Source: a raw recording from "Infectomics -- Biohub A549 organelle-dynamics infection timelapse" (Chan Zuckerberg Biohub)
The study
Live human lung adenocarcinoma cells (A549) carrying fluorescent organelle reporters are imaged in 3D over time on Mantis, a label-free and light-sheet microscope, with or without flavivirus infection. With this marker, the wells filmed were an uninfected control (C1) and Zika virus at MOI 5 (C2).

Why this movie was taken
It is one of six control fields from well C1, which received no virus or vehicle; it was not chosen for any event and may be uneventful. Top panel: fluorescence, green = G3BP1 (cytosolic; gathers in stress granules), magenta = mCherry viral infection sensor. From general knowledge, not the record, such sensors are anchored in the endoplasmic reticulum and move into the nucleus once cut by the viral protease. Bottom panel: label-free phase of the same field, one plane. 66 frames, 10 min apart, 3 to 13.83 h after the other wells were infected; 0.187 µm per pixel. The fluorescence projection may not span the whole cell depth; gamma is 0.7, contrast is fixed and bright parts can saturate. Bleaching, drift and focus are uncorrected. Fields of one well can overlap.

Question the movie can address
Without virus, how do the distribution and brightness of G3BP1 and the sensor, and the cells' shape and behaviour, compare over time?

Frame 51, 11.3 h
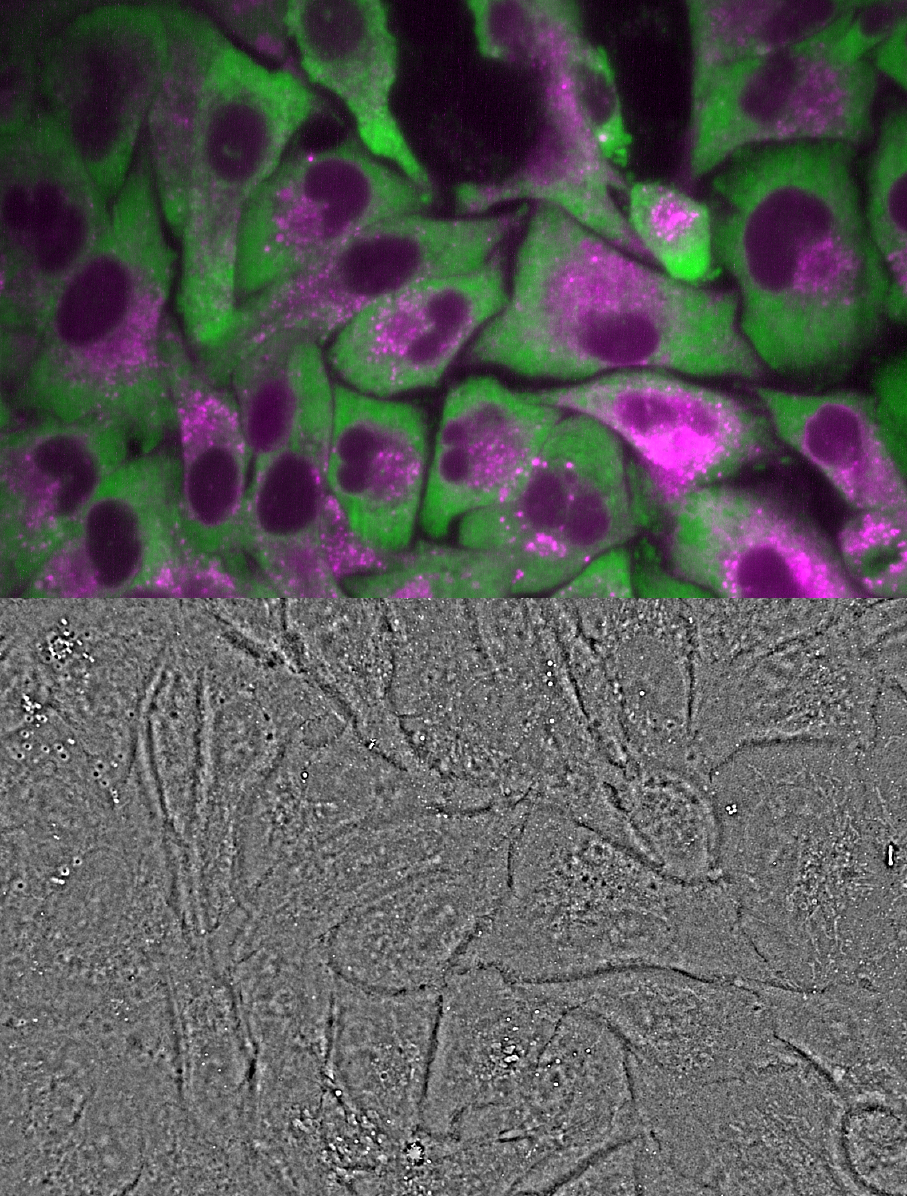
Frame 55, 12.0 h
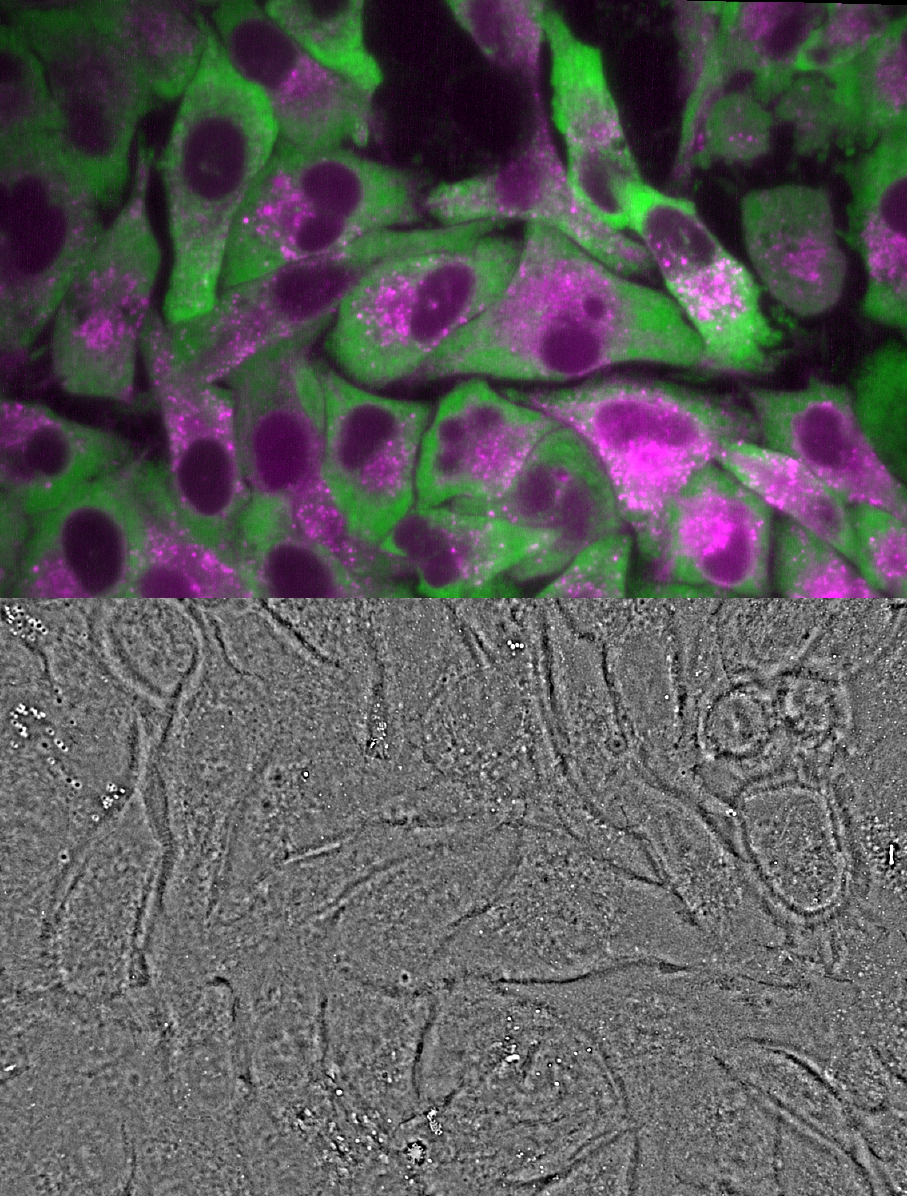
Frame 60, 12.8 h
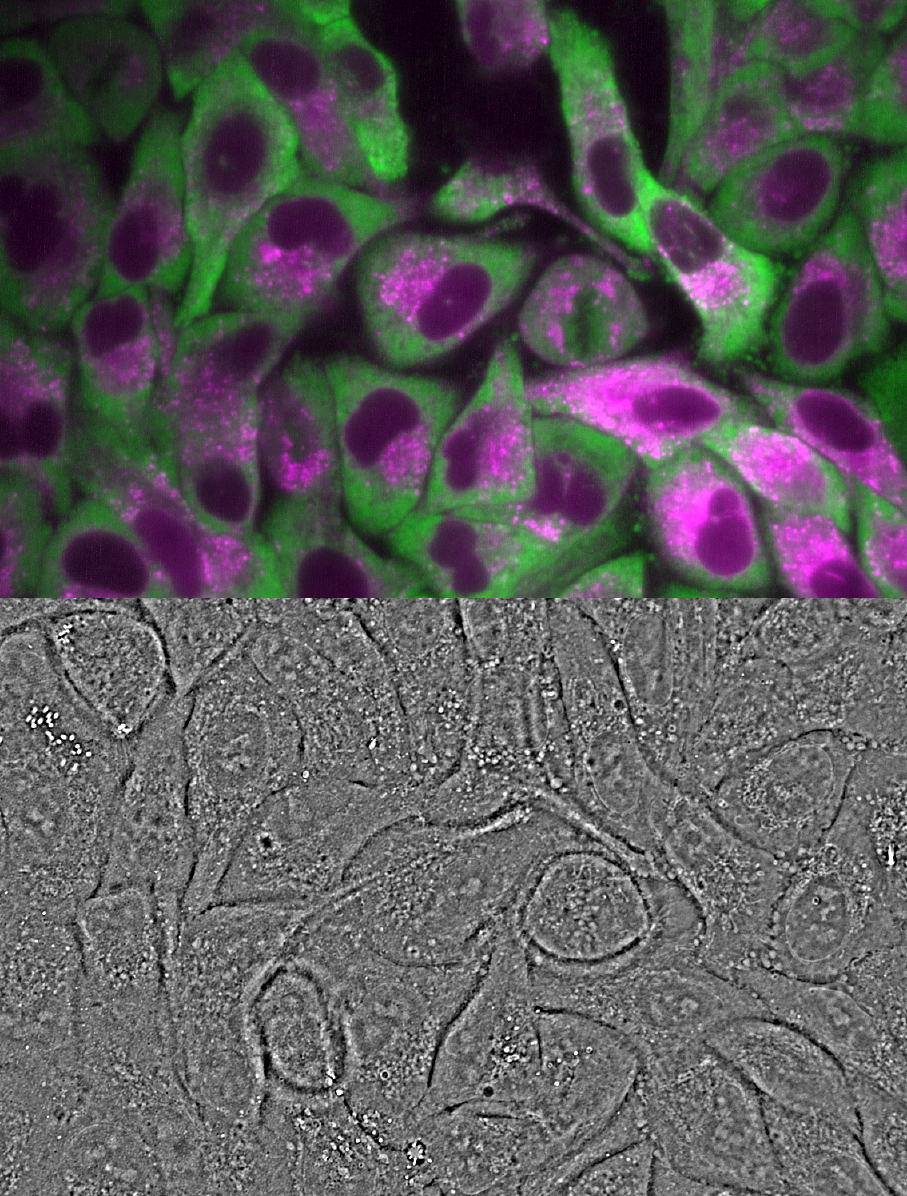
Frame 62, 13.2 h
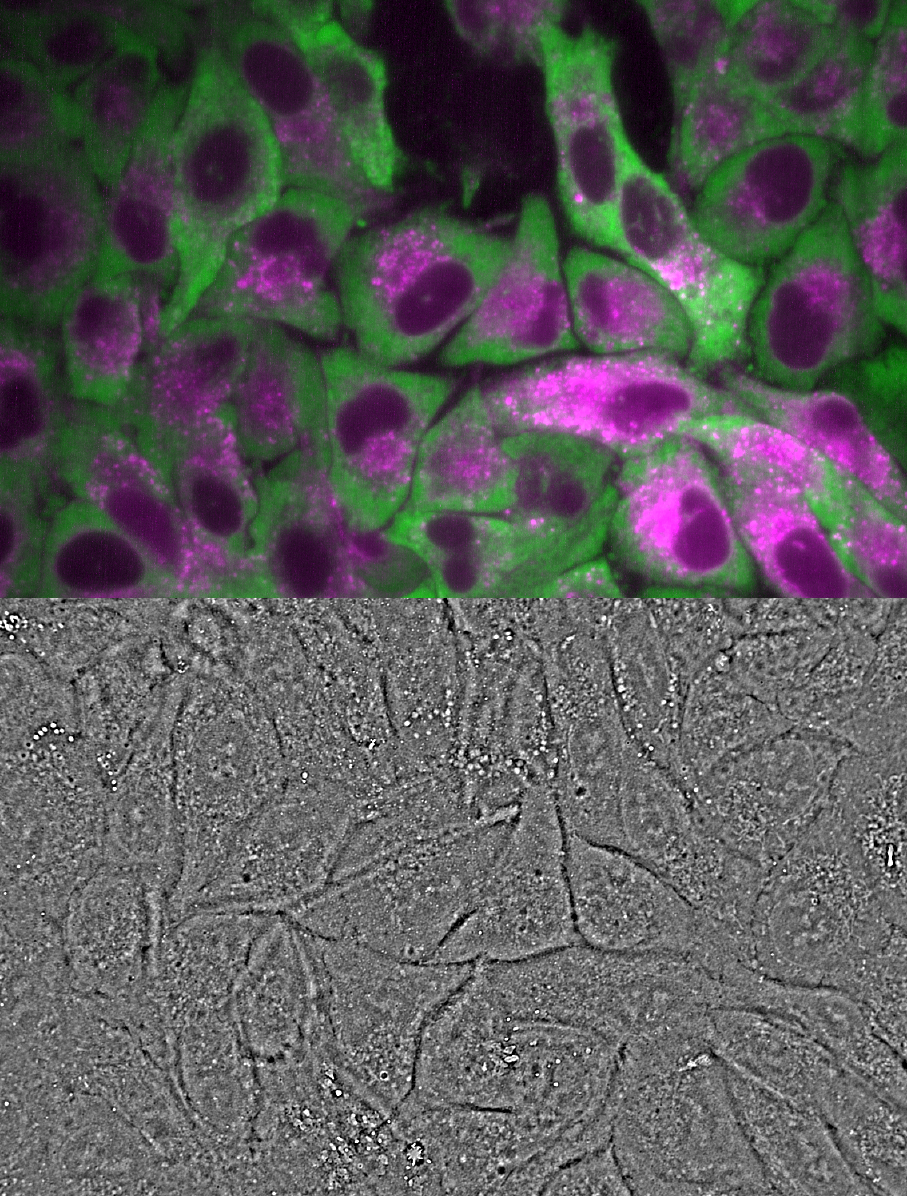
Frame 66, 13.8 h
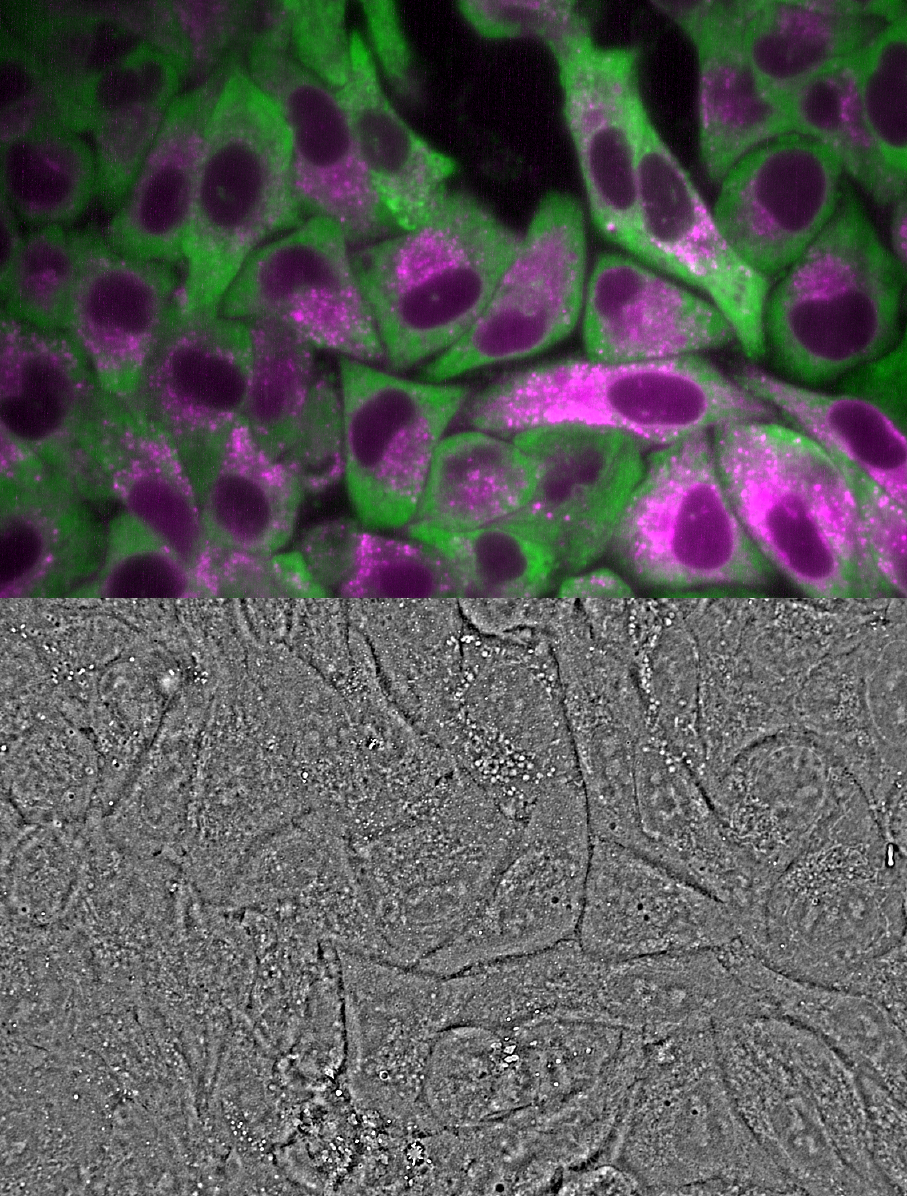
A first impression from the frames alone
Sister nuclei draw back together after division, with no clear border between them. The frames show two well separated bodies at 11.3 h. A broad G3BP1-bright band lies between two nuclei at 11.7-12.5 h and narrows by 12.8 h. By 13.2-13.8 h the nuclei lie almost touching in what looks like one continuous cytoplasm. It is established that a cleaved cell can fuse again through an open intercellular bridge and become binucleate, often when it is squeezed or poorly anchored. I infer that furrow regression is possible here. Two sisters packed side by side or overlapping in a narrow space would look the same, and the earlier apparently binucleate pair in this movie turned out to be overlap. The notes call these cells sisters end to end and do not discuss the convergence.

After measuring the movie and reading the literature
Sister cells part, then their nuclei converge
In one uninfected lung cancer cell division, the two daughters part and then crowd back until their nuclei almost touch in the projected image; whether they stayed two cells, as is likelier, or merged cannot be settled here.

The tests that would decide between two packed sisters and one binucleate cell (a membrane in 3D, a midbody label, exchange of G3BP1 between the halves) cannot be run on these projected movies. The two substitutes I could run failed their controls, so fusion is neither supported nor excluded.

What is seen, in one division: a bright spindle-shaped cell enters mitosis at frame 49 and is two bodies at frame 51. At frame 52 dark space lies between them, with nuclear centres 27.8 µm apart and edges 12.4 µm apart. They respread towards each other; by frame 66 the centres are 11.3 µm apart and the outlines nearly touch. Frame shifts move both nuclei together and do not explain this. A bright G3BP1 wedge between them, display-saturated at 54-57, thins and disappears from the line between the nuclei. It may be organelle-poor cytoplasm, overlap of two layers, or both. This is 1 of 3 recent sister pairs measured in the movie; the other two moved apart. I saw no clear case in three other control fields, which were only sampled.

What it means is less certain. A dark cleft appears on the lower flank at frame 59, but in only 1 of 7 transects, and it could be a notch from outside. At 62-66 no seam is visible in G3BP1 or phase, which favours fusion on its face. However, straight transects across eight apparent contacts between separate cells gave dips of 0.61-1.20, overlapping the 0.61-0.94 found inside single cells. Projection alone can hide a border, and overlap can make two nuclei look closer than they are in 3D.

I first took the unequal sensor puncta as evidence for separate cells. The control overturned this: the undivided mother was just as unequal across her one nucleus (1.7-2.8 per area, against 1.0-2.7 in the pair).

Because the daughters had been visibly separated and seams are easily lost here, I still favour close packing or overlap (about 75%), over regression (about 13%) or a lingering open bridge (about 8%). Crowding by dividing neighbours is a plausible but untested cause.

The nearest paper opened, PMC5702049, reports that most sisters in intestinal organoids remain neighbours; PMC5438690 reports binucleation by failed cytokinesis in tumour spheroids. Either reading is a known kind of event. The original 3D stack and the archive's virtual membrane channel are the next checks.

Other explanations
Furrow regression or re-fusion through a persisting bridge, giving a binucleate cell; about 13%. For: no seam at 62-66, similar median G3BP1 in the halves (0.35 and 0.30 at 66), which sisters would share anyway. Against: a wide dark gap opened at 51-52, cleft at 59. 
Still joined by an open bridge but not regressed; about 8%. No midbody marker; a thin or out-of-plane bridge in the dark gap would be missed. 
Upper body is an unrelated cell; about 3%. It appears as the mother divides and shares her brightness. 
Drift, splice or display artefact making the convergence; about 1%.

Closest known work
Nearest: PMC5702049 (opened), intestinal organoids: 70% of mitotic sisters remain neighbours (6.0 µm apart), 30% separate (12.9 µm). Same: sisters ending as close neighbours. Differs: 3D columnar epithelium, nuclear label, interkinetic migration. 
For the fusion rival: PMC5438690 (opened), binucleate tumour cells from failed cytokinesis in spheroids; differs in 3D setting and actin/DNA labels. PMC4910772 (opened), binucleation from nanotubes blocking the contractile ring; differs in having an obstruction. 
PMC2893098 (opened): passages read concern centriole movement in cytokinesis, not nuclear convergence. PMC5823655 (abstract only): abscission by mechanical force. 
Left as new: only one more example, in A549 with a G3BP1 reporter.

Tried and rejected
Threshold segmentation of nuclei leaked; replaced by radial contours. Brightest-path border test: pair ratio 0.65 at 66, but the minimum lies beside the upper nucleus; 6 of 8 neighbour pairs gave 0.87-1.18, overlapping within-cell 0.87-1.00. Straight-transect border test: contacts and within-cell lines overlap; the frame-59 transect ran outside the cell, so its 0.27 is invalid, and pair values at 60-66 scatter from 0.47 to 0.79 with placement. Puncta segregation: failed its single-cell control, so the first draft's 'about three times' argument and 85% were withdrawn; the raw ratio was 1.1-3.6, and the mask changed area around 59-60.

